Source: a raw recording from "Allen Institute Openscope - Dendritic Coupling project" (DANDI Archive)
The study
Awake head-fixed mice, free to run on a wheel, watch a screen while a dual-beam two-photon mesoscope records two depths of a visual cortical area at once, to study coupling between apical dendrites and cell bodies of pyramidal neurons. Mice are habituated to Gabor-patch sequences and natural movies, whose patterns are violated in later sessions.

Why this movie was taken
It is one recording of many, not chosen for what it shows, with no pattern violations. Female mouse 662470 (Rbp4-Cre;Camk2a-tTA;Ai93, 84 days old), lateromedial visual area; GCaMP6f in layer 5 pyramidal neurons brightens as calcium rises with activity. Left: nominal depth 16 µm, aimed at apical dendrites; right: 360 µm, aimed at cell bodies. A bright cell can ghost at the same spot in the other panel (crosstalk). Blank screen 0 to 9.8 s, then Gabor sequences to 50.2 s (four 0.3 s images, then 0.3 s blank, every 1.5 s). Mean running speed is 0 cm/s throughout. Recorded at 9.5 Hz, motion-corrected and denoised by the authors; 3 raw frames averaged per frame (about 0.3 s), so single images are barely resolved. Contrast fixed, set separately per panel. Scale not recorded; orientation may be rotated or mirrored.

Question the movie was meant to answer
How does activity in each plane behave during blank screen and regular Gabor sequences, and is activity in the two planes related?

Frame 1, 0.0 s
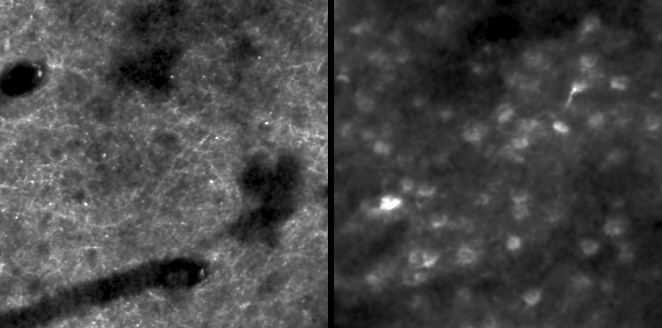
Layer 5 pyramidal neurons span much of the cortical depth: the cell body integrates input and fires, while its apical dendrite climbs to layer 1 and branches into a tuft, where feedback from other areas arrives. From other work, back-propagating spikes can carry calcium into the tuft, and dendritic calcium spikes can drive bursts at the soma, so the two compartments may be active together or separately. The recording will test this as a blank screen gives way to regular Gabor sequences.

In the superficial plane, a dense mesh of fine processes with small bright puncta fits tuft dendrites cut at many angles. Unlabelled blood vessels run through it as dark tubes and patches, some of which probably also shade tissue below. In the deep plane, cell bodies are scattered; several look ring-like, as expected when GCaMP6f stays out of the nucleus. One bright cell shows a tapering process, probably a proximal dendrite.

The mouse is still and the screen blank. Most somata are dim and a few are bright, consistent with sparse spontaneous activity, but one frame cannot separate high calcium from strong indicator expression. Nor can tuft branches be assigned to these somata, since many may belong to cells outside the deep plane.

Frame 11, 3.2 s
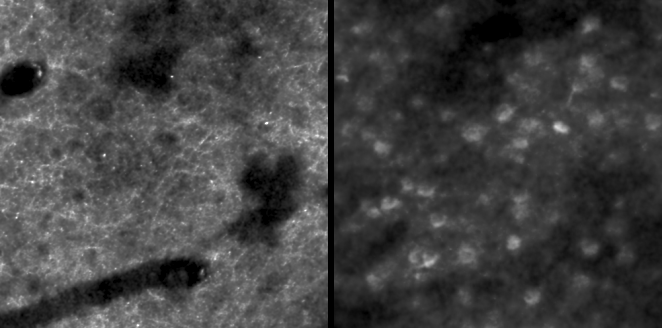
The brightest deep neuron is recovering from a burst of spontaneous firing that began before the recording. Its GCaMP6f signal peaks at 0.3 s, falls most steeply over the next half second or so, then levels off by about 3 s, leaving a dim soma like its neighbours. This fits calcium being pumped out of the cytosol while the indicator releases its calcium. A single spike's GCaMP6f signal usually fades faster in other work, so several spikes or some trailing firing probably preceded this decline, although denoising may stretch it.

The cell with the tapering process also dims at its base, while the thin process stays visible. This settles part of the first note's uncertainty: these two were bright because of calcium, whereas the compact bright soma nearer the process barely changes, so strong expression or sustained high calcium remain possible there.

No single tuft branch shows a matching fall, but the diffuse signal between identifiable cells and branches drops by about 6% in the tuft plane and 10% in the deep plane. Background activity is probably settling in both compartments together. The missing branch signal does not demonstrate uncoupling, because these neurons' tufts may lie outside the superficial field.

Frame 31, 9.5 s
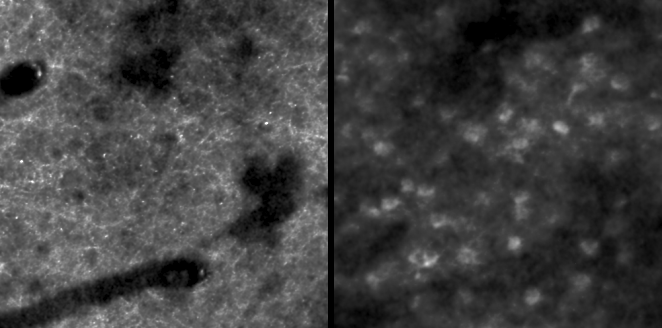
With the screen still blank, layer 5 neurons fire sparsely and at different times. A small spot in the deep plane, probably a dendrite in cross-section or the edge of a cell, flashes near 4.1 s. By 5.4 s one soma of a close pair has brightened sharply while its neighbour barely changes, and cells at the field edge brighten too; another, beside the deep vessel shadow, peaks at 6.0 s. The paired soma is already partly dimmed at 6.3 s and near baseline by 7.3 s, as expected from a few spikes or a short burst, then calcium clearance. With no image or running, internal cortical activity is the likely driver.

Tuft branches near the large vessel shadow brighten locally around 4.1 s, before that soma, so nothing links the two.

Just before the Gabors, the tuft produces a brief event of its own. Two short, stubby segments in mid-field and thin pieces beyond them light up from 8.8 s, peak together at 9.2 s and are mostly dark by 9.5 s. One neuron's tuft, or shared input to several, could do this. No soma in view fires with it, so its parent cell is probably outside the imaged plane.

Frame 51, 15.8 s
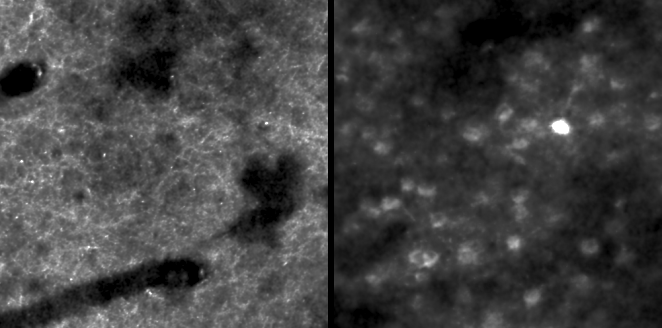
Gabor sequences have now been on for about 6 s without switching on the layer 5 population: diffuse signal changes by less than about 2% at their onset, and single neurons still fire at different times. One soma of a close pair peaks at 13.6 s and is back near baseline by 14.8 s, while its neighbour stays dim, as expected from a short burst followed by calcium clearance. Then the compact bright soma near the tapering process surges between 15.1 and 15.8 s, probably through a strong burst. This cell can clearly respond, so strong GCaMP6f expression now better explains its steady brightness.

In the tuft, two short segments on opposite sides of the large vessel act as a unit, flashing together at 12.0 to 12.3 s and again at 13.3 to 13.6 s. A cell cut by the deep field's border rises modestly with the first flash and more strongly with the second, peaking at 13.6 to 13.9 s. It lies well to the side of both segments, arguing against crosstalk, so this is a candidate soma-tuft pair, by back-propagation, dendritic spikes or shared drive. Other short segments light up at 15.8 s with the compact soma, a single coincidence.

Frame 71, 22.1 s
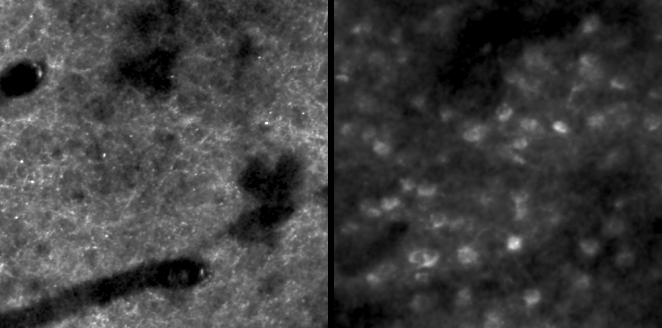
The compact soma near the tapering process is clearing calcium after its burst: by 16.7 s about half of the rise in its GCaMP6f signal is gone, and by 18.0 s it is close to its earlier steady brightness. No comparable surge is seen during the next several Gabor sequences, so its burst was not a reliable response to every repeat, although weak or brief responses could be missed.

Other layer 5 neurons take their turn, three of them in quick succession. An elongated mid-field profile, perhaps a dendrite or the edge of a soma, peaks at 19.6 s, a soma deep in the lower group at 19.9 s and a small cell just beneath the close pair at 20.2 s. All are dim by 21.1 s, fitting a few spikes each. The cluster may reflect shared input or chance. By 22.1 s a different, round soma rises while its neighbours barely change.

In the tuft, the segments lit at 15.8 s have faded by 16.7 s, while the compact soma also dims, which permits back-propagating spikes but cannot establish shared ancestry. One of the two segments flanking the large vessel flashes again at 17.4 to 17.7 s with a weak rise in the cell at the deep field's border. The tuft mesh shows no clear counterpart to the later somatic events.

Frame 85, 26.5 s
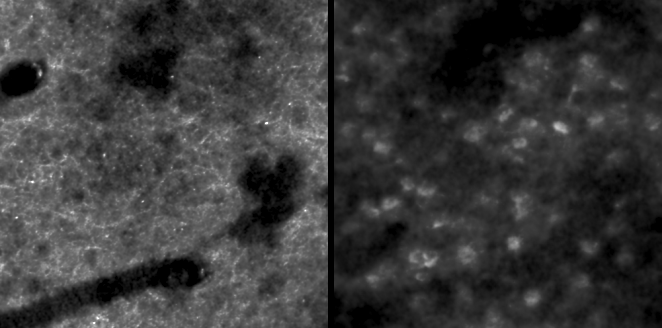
The round soma that rose at 22.1 s is now clearing calcium. Its GCaMP6f signal peaks at 22.4 s, drops most by 22.7 s, then declines more slowly and stays low through 26.5 s, as expected when a few spikes or a short burst are followed by calcium extrusion. No other soma shows a comparable surge over roughly three more Gabor sequences, so the regular images still do not recruit a visible layer 5 population response, though weak responses could be missed.

The tuft has its own brief event. At 24.9 to 25.2 s a slender branch above the heart-shaped vessel shadow brightens along its length, with a scatter of puncta elsewhere, and it has faded by 25.9 s. No active soma lies at the same spot in the deep plane, which argues against crosstalk, and the round soma had already recovered. Local synaptic input or a dendritic spike could explain it, but so could back-propagation from an unimaged cell body.

Between 25.6 and 26.5 s both planes then dim together, by about 9% in the tuft plane and 13% in the deep plane, while vessels and cells keep their places. A brief lull in diffuse layer 5 activity would do this, as would more absorption by blood; movement is not needed.

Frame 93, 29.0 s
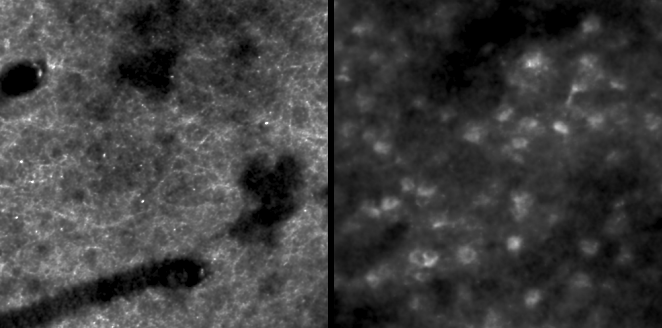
Layer 5 firing passes from one neuron to others as the Gabor sequences continue. The round soma that fired at 22.4 s fires again: it begins to rise by 27.5 s, peaks at 28.1 s, and is nearly back to its starting level by 29.0 s, fitting a few spikes followed by calcium clearance. Its two events are about 5.7 s apart, with several Gabor sequences between them that drew no surge, so it is not answering every repeat. As it recovers, a patchy cell beside the upper vessel shadow brightens by 28.7 s and is still bright at 29.0 s. The cell with the tapering process also brightens at its base and along the process, so calcium is probably rising in soma and proximal dendrite together. The compact soma nearby stays steady, arguing against a general brightening. The near-coincidence of these two cells could be shared input or chance.

In the tuft, a single punctum between the large vessels brightens by 27.5 s and remains visible, while the mesh shows no broad surge. It does not lie over any of the active somata, so crosstalk is unlikely, but its parent neuron is unknown. The diffuse signal that dipped at 26.5 s is recovering in both planes.

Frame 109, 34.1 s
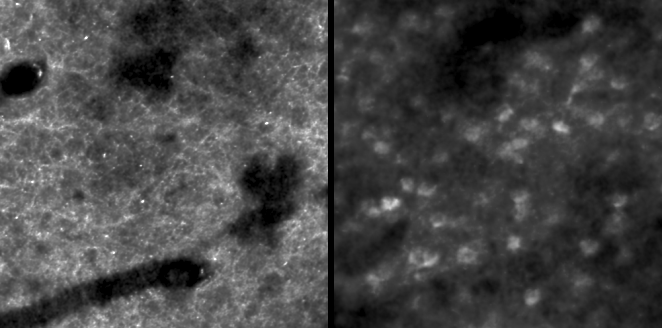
Tuft dendrites now produce their most extensive event so far, in two steps. The segments flanking the large vessel, active at 12.0 and 13.6 s, light up again at 29.3 to 29.7 s, and the same cell at the deep field's border rises with them. Branches in a far corner share this first step. Segments around the heart-shaped vessel shadow then peak at 29.7 to 30.0 s and most have faded by 30.6 s. The staggered onset fits at least two neurons. The border cell's third match strengthens the case that it and the vessel-flanking segments belong together, by back-propagation, dendritic spikes or persistent shared drive.

No imaged soma surges with the heart-side segments. In V1, nearly all tuft events also appear in the soma [PMC6974354], so their parent is probably unimaged. The cell with the tapering process flares at 29.3 s and again, along its process, at 30.9 s.

At 32.5 s a mid-field soma flares beside a steady neighbour while three distant tuft puncta brighten, and all largely fade by 33.1 s. From 33.8 s diffuse signal begins to climb in both planes, reaching about 14% (tuft) and 19% (deep) above its recent level at 34.1 s, as the neuron that was bright at the start rises again.

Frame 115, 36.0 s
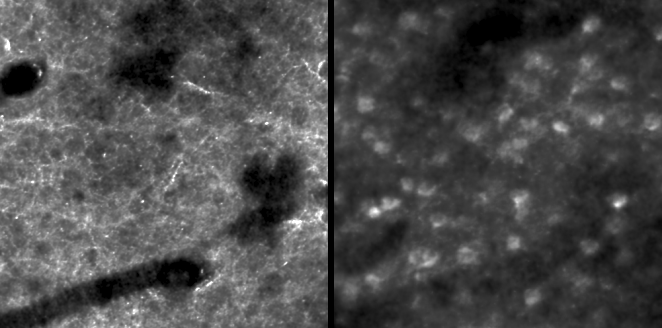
Layer 5 has shifted, within about a second, into a more active state in both compartments. At 34.4 s diffuse signal stands about 20% (tuft) and 27% (deep) above its level two seconds earlier, and dozens of tuft segments and puncta across the field light up at once. By 36.0 s it is about 21% and 38% up. Vessels and cells stay in place, so movement does not explain this. The mouse is not running, but arousal can rise during stillness in other work [PMC5105162], a likely but untested cause.

On this raised background, distinct branches flare. A beaded branch in mid-field emerges by 34.4 to 34.7 s and persists, another beside the upper vessel shadow begins at 35.7 s, and by 36.0 s that branch is bright along with segments below the heart-shaped shadow and toward opposite edges, fitting several neurons receiving shared input.

Somata fire in sequence. A small soma surges at 34.4 s, as does a short segment at the end of the large vessel, which flashes again at 36.0 s. Two cells below the deep vessel shadow peak at 35.0 s, and one of the pair above it at 35.7 s. The Gabors have run since 9.8 s, so their onset is not the trigger.

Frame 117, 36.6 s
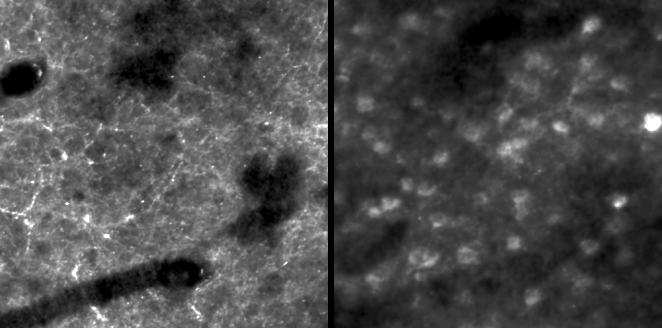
Activity in the tuft moves to different dendrites while both planes reach their highest diffuse signal so far, about 22% (tuft) and 42% (deep) above the level before 33 s. The branches beside the upper vessel shadow and near the heart-shaped shadow persist at 36.3 s but have largely faded by 36.6 s, when a scattered set lights up on the opposite side, including beaded branches and short segments flanking the large vessel.

That set contains the same three puncta that flashed at 32.5 s, and the mid-field soma that flared then rises again at 36.6 s in step with them. It lies far from the puncta, so crosstalk cannot explain the pairing. A repeat after four seconds makes one neuron's soma and tuft, or two cells driven together, more likely than chance.

Many other somata join in. Several separated cells, including one beside the deep vessel shadow, flash together at 36.3 s, and the small soma that surged at 34.4 s bursts again. A soma at the deep field's edge, modestly bright at 36.0 s, rises at 36.3 s and becomes the brightest cell by 36.6 s, fitting a building burst. It too coincides with the tuft set, but for the first time, so that link is weaker.

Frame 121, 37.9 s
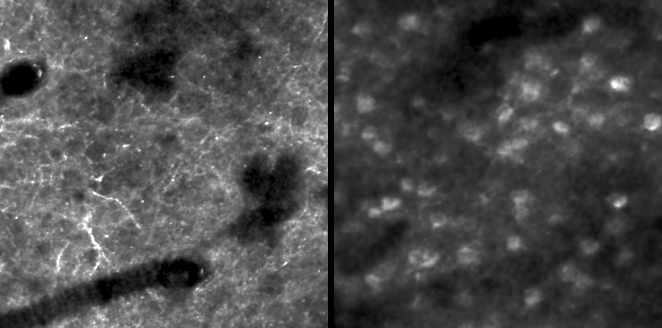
The tuft is handing activity from one set of dendrites to another within about a second. The scattered branches of the last event stay bright at 36.9 s and fade almost together by 37.2 s. Thin segments above them light up modestly at 37.2 to 37.5 s, and at 37.9 s a forked, nearly continuous arbor flares just above the large vessel. Its connected shape fits one neuron's tuft, or neighbouring branches of it, better than scattered input to many cells. A dendritic calcium spike or back-propagating burst could produce this.

Layer 5 somata also take turns. The mid-field cluster peaks at 36.9 s and fades by 37.5 s, while the edge soma clears calcium more slowly. At 37.2 s several separated cells brighten briefly together, hinting at shared drive. Two others rise at 37.9 s, alongside the forked arbor but far from it laterally. Crosstalk is therefore unlikely, but common ancestry remains unproven.

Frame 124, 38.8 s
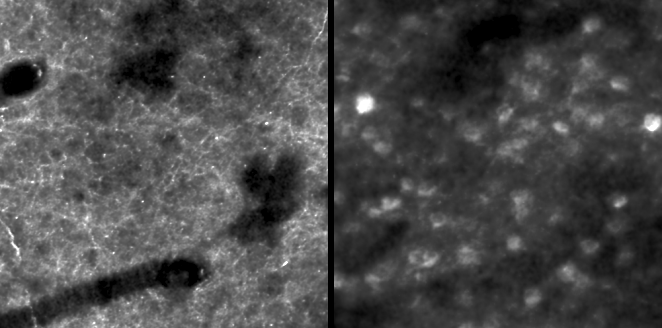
The tuft's forked arbor finishes its calcium event as activity moves to other dendrites. It stays bright through 38.2 s. By 38.5 s its side branches have mostly faded while its thicker central stem still glows, and by 38.8 s all of it is gone. That order fits thin branches clearing calcium faster, and the shared course supports one neuron's tuft. A single branch near the field edge then lights up, with another on the far side brightening more weakly.

In the deep plane, one mid-field soma follows the arbor closely: it was one of the two cells rising at 37.9 s, peaks at 38.2 s while the arbor is still bright, and is fading at 38.5 s. This is its only surge so far, and it lies far from the arbor laterally, so crosstalk is unlikely and coupling is plausible, though another soma also peaks at 38.2 s. A soma near one edge rises slightly at 38.5 s and surges by 38.8 s, probably with a strong burst, while the soma at the opposite edge brightens again. Each has an active tuft branch on its own side of the field, but not directly above it. Coupling or shared drive is possible, though with activity this frequent, chance coincidences are expected too.

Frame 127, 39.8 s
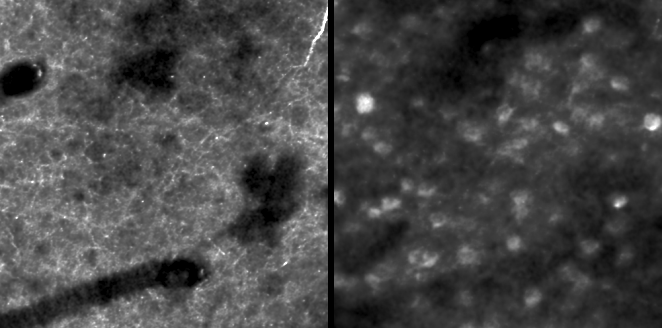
The branch that was only faintly active on the far side of the tuft now carries a strong calcium event. It brightens sharply by 39.1 s and remains bright along a continuous length through 39.8 s, longer than most earlier tuft events. Repeated dendritic spikes or back-propagating bursts could sustain it. Meanwhile, the branch near the opposite edge fades by 39.4 s and is nearly gone by 39.8 s, and scattered short segments flare at 39.1 s, then mostly clear.

The edge soma that surged at 38.8 s stays near its peak through 39.4 s and dims by 39.8 s. It thus outlasts the fading branch on its own side, which fits quicker clearance in thin dendrites but also unrelated activity. The soma at the opposite edge, on the side of the sustained branch, remains bright and dims only slightly, so coupling is possible but unproven. Two smaller cells brighten at 39.8 s as a patchy cell finishes fading, so layer 5 firing remains sparse and staggered.

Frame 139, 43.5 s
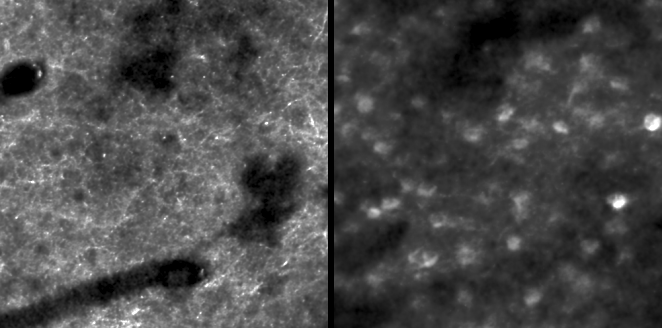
The sustained tuft branch ends its calcium event. It is still strongly bright at 40.4 s, has lost about half its rise between 41.0 and 41.3 s, and is back near its resting level by 41.7 s. It was therefore strongly active for about 2 s, long for a thin dendrite. A small second peak in the branch at 40.4 s matches a second peak in the soma at the field edge on the same side, so trailing events probably prolong it. The soma falls by 41.0 s as the branch dims, and stays bright after the branch has faded, then rises again at 42.6 to 43.2 s while the branch stays dark. This permits coupling without establishing it.

The slender branch just below, the one active at 24.9 s, takes over: it rises from 41.0 s, peaks near 41.7 to 42.0 s and fades slowly.

Other layer 5 somata still take turns: a mid-field cell brightens at 41.0 s, and one of the close pair flares at 41.7 s, then clears calcium. At 43.5 s the small soma active since 34.4 s surges with a new burst, and the short segment at the end of the large vessel brightens with it, as at 34.4 s. It does not lie above the soma, so crosstalk is unlikely, and coupling gains support.

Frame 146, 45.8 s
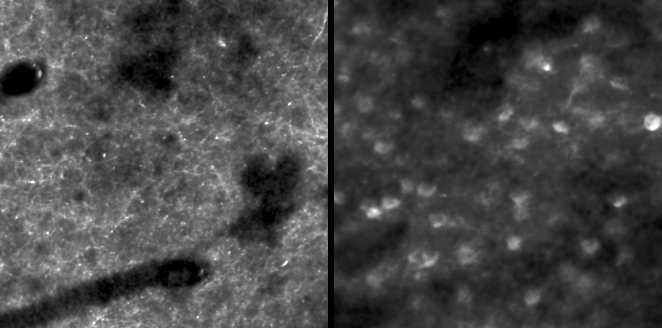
Layer 5 dendrites and somata that were active before are recruited again. At 44.2 to 44.5 s the two stubby mid-field tuft segments that flashed together at 9.2 s, before the Gabors, light up together once more. A pair that fires as a unit 35 s apart probably belongs to one neuron, but no soma in view matches both events.

The soma at the field edge, still clearing calcium from its earlier activity, dims to 44.2 s, then surges by 44.8 s with its short process, probably through a renewed burst. The long edge branch that was active from 39.1 to 41 s lights up again from 44.8 s, one image after the soma starts to rise, and both decline, with the branch mostly faded by 45.8 s and the soma still bright. It does not lie over the soma, so crosstalk is unlikely. Soma before branch would fit back-propagation, but the branch was silent during this soma's surges at 36.6 s and about 43 s, so the pairing is inconsistent and shared drive is as likely.

The small soma that surged at 43.5 s clears its calcium steadily. At 45.4 s a compact deep spot, perhaps a dendrite in cross-section, and a nearby but displaced tuft segment brighten together.

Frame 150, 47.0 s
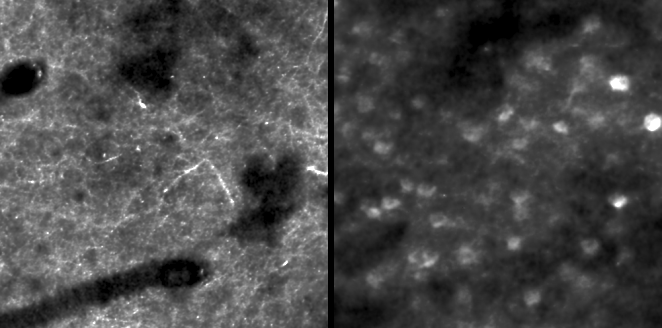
Layer 5 now pairs an abrupt somatic burst with a multi-branch tuft event. The patchy soma above the bright edge soma stays dim through 46.7 s, then surges by 47.0 s, fitting a strong burst. In the same 0.3 s step, two tuft limbs meeting at an apparent fork light up beside the heart-shaped vessel shadow, along with a segment at the field edge and short pieces farther off. The fork suggests one neuron's dendrite, with the scattered pieces perhaps from others. None lies over the patchy soma, so crosstalk is unlikely. Coupling or shared drive fits, but their order is unresolved.

Two other somata show that the compartments need not flare together visibly. The edge soma surges again at 46.4 s with a cell below it, and both hold through 46.7 s and ease slightly by 47.0 s, yet no tuft branch flares strongly until 47.0 s. This weakens the earlier pairing of the edge soma with nearby branches, although its tuft may lie outside the imaged plane.

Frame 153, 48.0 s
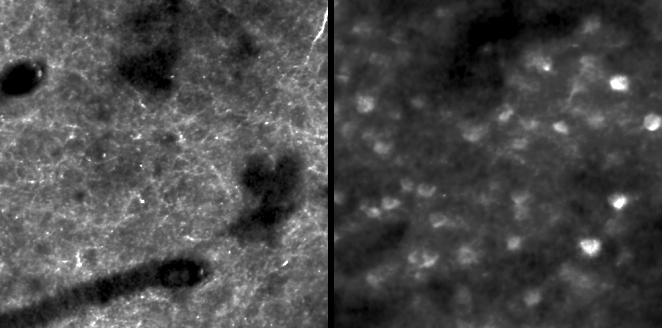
Layer 5's paired event separates into phases. The patchy soma keeps loading calcium, peaking at 47.3 s and staying strong at 47.6 s before easing by 48.0 s, which fits a burst lasting a few hundred milliseconds. The forked tuft limbs are still bright at 47.3 s but fade sharply by 47.6 s and are nearly gone by 48.0 s. Faster clearance in thin dendrites would explain that order if they share a neuron, but unrelated cells could also produce it. A long branch at the field edge on the soma's side, faint at 47.0 s, brightens by 47.3 s and outlasts the fork, so these branches probably do not share a single calcium event.

As the fork fades, the two stubby mid-field segments seen together at 9.2 and 44.2 s peak together again at 47.6 s, and the compact deep spot of 45.4 s flashes with them. The spot did not join their earlier events, so shared drive or chance is likelier than one neuron.

Another soma, ring-like and dim through 47.6 s, surges by 48.0 s as the cell below the edge soma re-brightens. A soma on the opposite side also rises from 47.6 s. New tuft signal at 48.0 s is limited to a short segment above the large vessel and scattered puncta, none near the ring-like soma.

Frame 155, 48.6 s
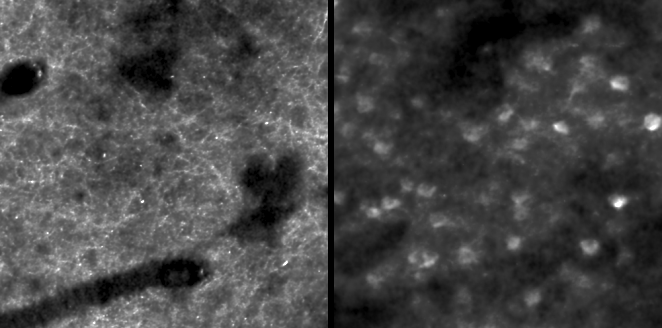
Layer 5 is now mostly clearing calcium, with no new strong surge in either compartment. The ring-like soma that surged at 48.0 s falls steeply through 48.3 s and is close to its neighbours by 48.6 s, its dim nucleus visible again. So quick a decline fits a brief burst with little trailing firing. The soma on the opposite side also returns near baseline, while the patchy soma continues its slower decline. The edge soma stays bright and the cell below it dims only slightly, so continued spiking or a larger calcium load probably sustains them.

In the tuft, the short segment above the large vessel is gone by 48.3 s. The long edge branch weakens in the same step and has nearly vanished by 48.6 s, while the patchy soma is still visibly bright. Faster clearance in a thin dendrite permits a shared parent neuron. However, the edge soma's persistence without a comparably bright branch shows again that somatic calcium can remain high without a visible tuft partner.

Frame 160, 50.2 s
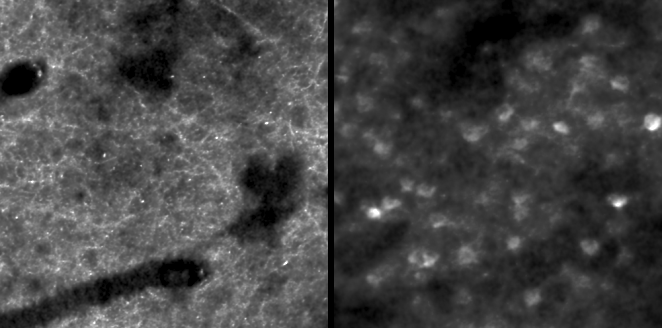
Layer 5 ends the recording with a tuft event in two waves while separate somata burst. A forked branch near the field edge and a long, thin branch beyond the upper vessel shadow begin to brighten at 48.9 s, flare at 49.2 s and are much weaker by 49.5 s. Segments flanking the heart-shaped shadow then peak at 49.5 s and mostly fade by 49.9 s. The staggered timing argues against one uniform event and fits several tufts sharing drive, or successive dendritic spikes.

One soma of the pair above the deep vessel shadow already surges at 48.9 s and peaks at 49.2 s, but lies across the field from these branches. The edge soma re-brightens at 49.2 to 49.5 s and the small soma below it at 49.5 s, when the latter's usual vessel-end segment also brightens.

Overall, individual somatic firing stayed staggered, but the system changed state at about 34 s. From then on both planes were brighter and more active, and diffuse signal rose and fell by about 2% with the 1.5 s Gabor cycle, which it had not done earlier. A few soma-tuft pairs recurred: the border cell with the vessel-flanking segments, the mid-field soma with three puncta, and the small soma with the vessel-end segment. None could be traced to one neuron.

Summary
Layer 5 pyramidal neurons fire from deep cell bodies, while their apical tufts receive feedback input near the surface. In V1, nearly all tuft events also appear in the soma, but many somatic events fade before reaching the tuft [PMC6974354]. Here, GCaMP6f first showed sparse, staggered activity. During the blank screen one soma recovered from earlier firing (0 to 3.2 s), a few others flashed, and several tuft segments lit together at 9.2 s. After Gabors began at 9.8 s little changed: single somata took turns and brief tuft events came at 12.0 to 13.6, 24.9 and 29.3 to 30.0 s. Diffuse signal dipped in both planes at 26.5 s.

Between 33.8 and 34.4 s both planes changed state. Diffuse signal rose by about 20% in the tuft plane and 27% in the deep plane, then to 22% and 42% at 36.3 s, and stayed raised. Tuft events became frequent: scattered branches at 36.6 s, a forked arbor at 37.9 s, an edge branch from 39.1 to about 41 s, and a two-wave event at 49.2 to 49.5 s. Many more somata burst, including a field-edge soma from 36.3 s to the end. Most tuft events faded within a second.

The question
The movie answers this partly. Activity was similar in the blank and early Gabors, with almost no step at Gabor onset (under 2%). After 34 s, diffuse signal in both planes followed the 1.5 s Gabor cycle weakly (about 2%), peaking roughly 0.7 s after each sequence began, so the Gabors then did drive layer 5. Another mouse's area in the same dataset showed the same period and timing in both planes, throughout its Gabors. No single soma answered every repeat.

The planes are related. Their diffuse signals rise and fall together, and local activity in the two planes correlates after 34 s beyond chance (r about 0.56). Some pairs recur without spatial overlap, arguing against crosstalk: a border cell with segments flanking the large vessel (12.0, 13.6 and 29.3 s), a mid-field soma with three puncta (32.5 and 36.6 s), and a small soma with a segment at the vessel's end (including 34.4, 43.5 and 49.5 s). But the heart-side segments at 30.0 s and the stubby segments at 9.2 s had no matching soma, and the edge soma often surged without a tuft partner. No branch could be traced to a soma, so shared input remains possible.

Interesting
First, the shift at 34 s came 24 s after Gabor onset, without running, and Gabor-locked signal appeared only afterwards. Arousal can rise during stillness [PMC5105162], and might open layer 5 to visual input. I am sure of the shift, fairly sure of the locking (only about 11 cycles), and guessing at the cause. Pupil and face tracking with repeated blank and Gabor blocks would test it.

Second, tuft segments recur in fixed groups. Two stubby segments fired together at 9.2, 44.2 and 47.6 s, with and without Gabors. They probably belong to one neuron's tuft, since sibling branches are usually highly correlated in V1 [PMC6974354]. I am confident of the recurrence, less so of the ancestry. Sparse labelling with traced dendrites would settle it.

Third, tuft events differed in duration: the forked arbor faded within a second, side branches before stem, whereas the edge branch stayed strongly active for about 2 s, with a second small peak that suggests repeated events. Branch thickness, repeated spikes or long dendritic plateaus could explain this. I am moderately sure of the contrast. Faster imaging of single neurons, with NMDA-receptor or calcium-channel block, would separate these.

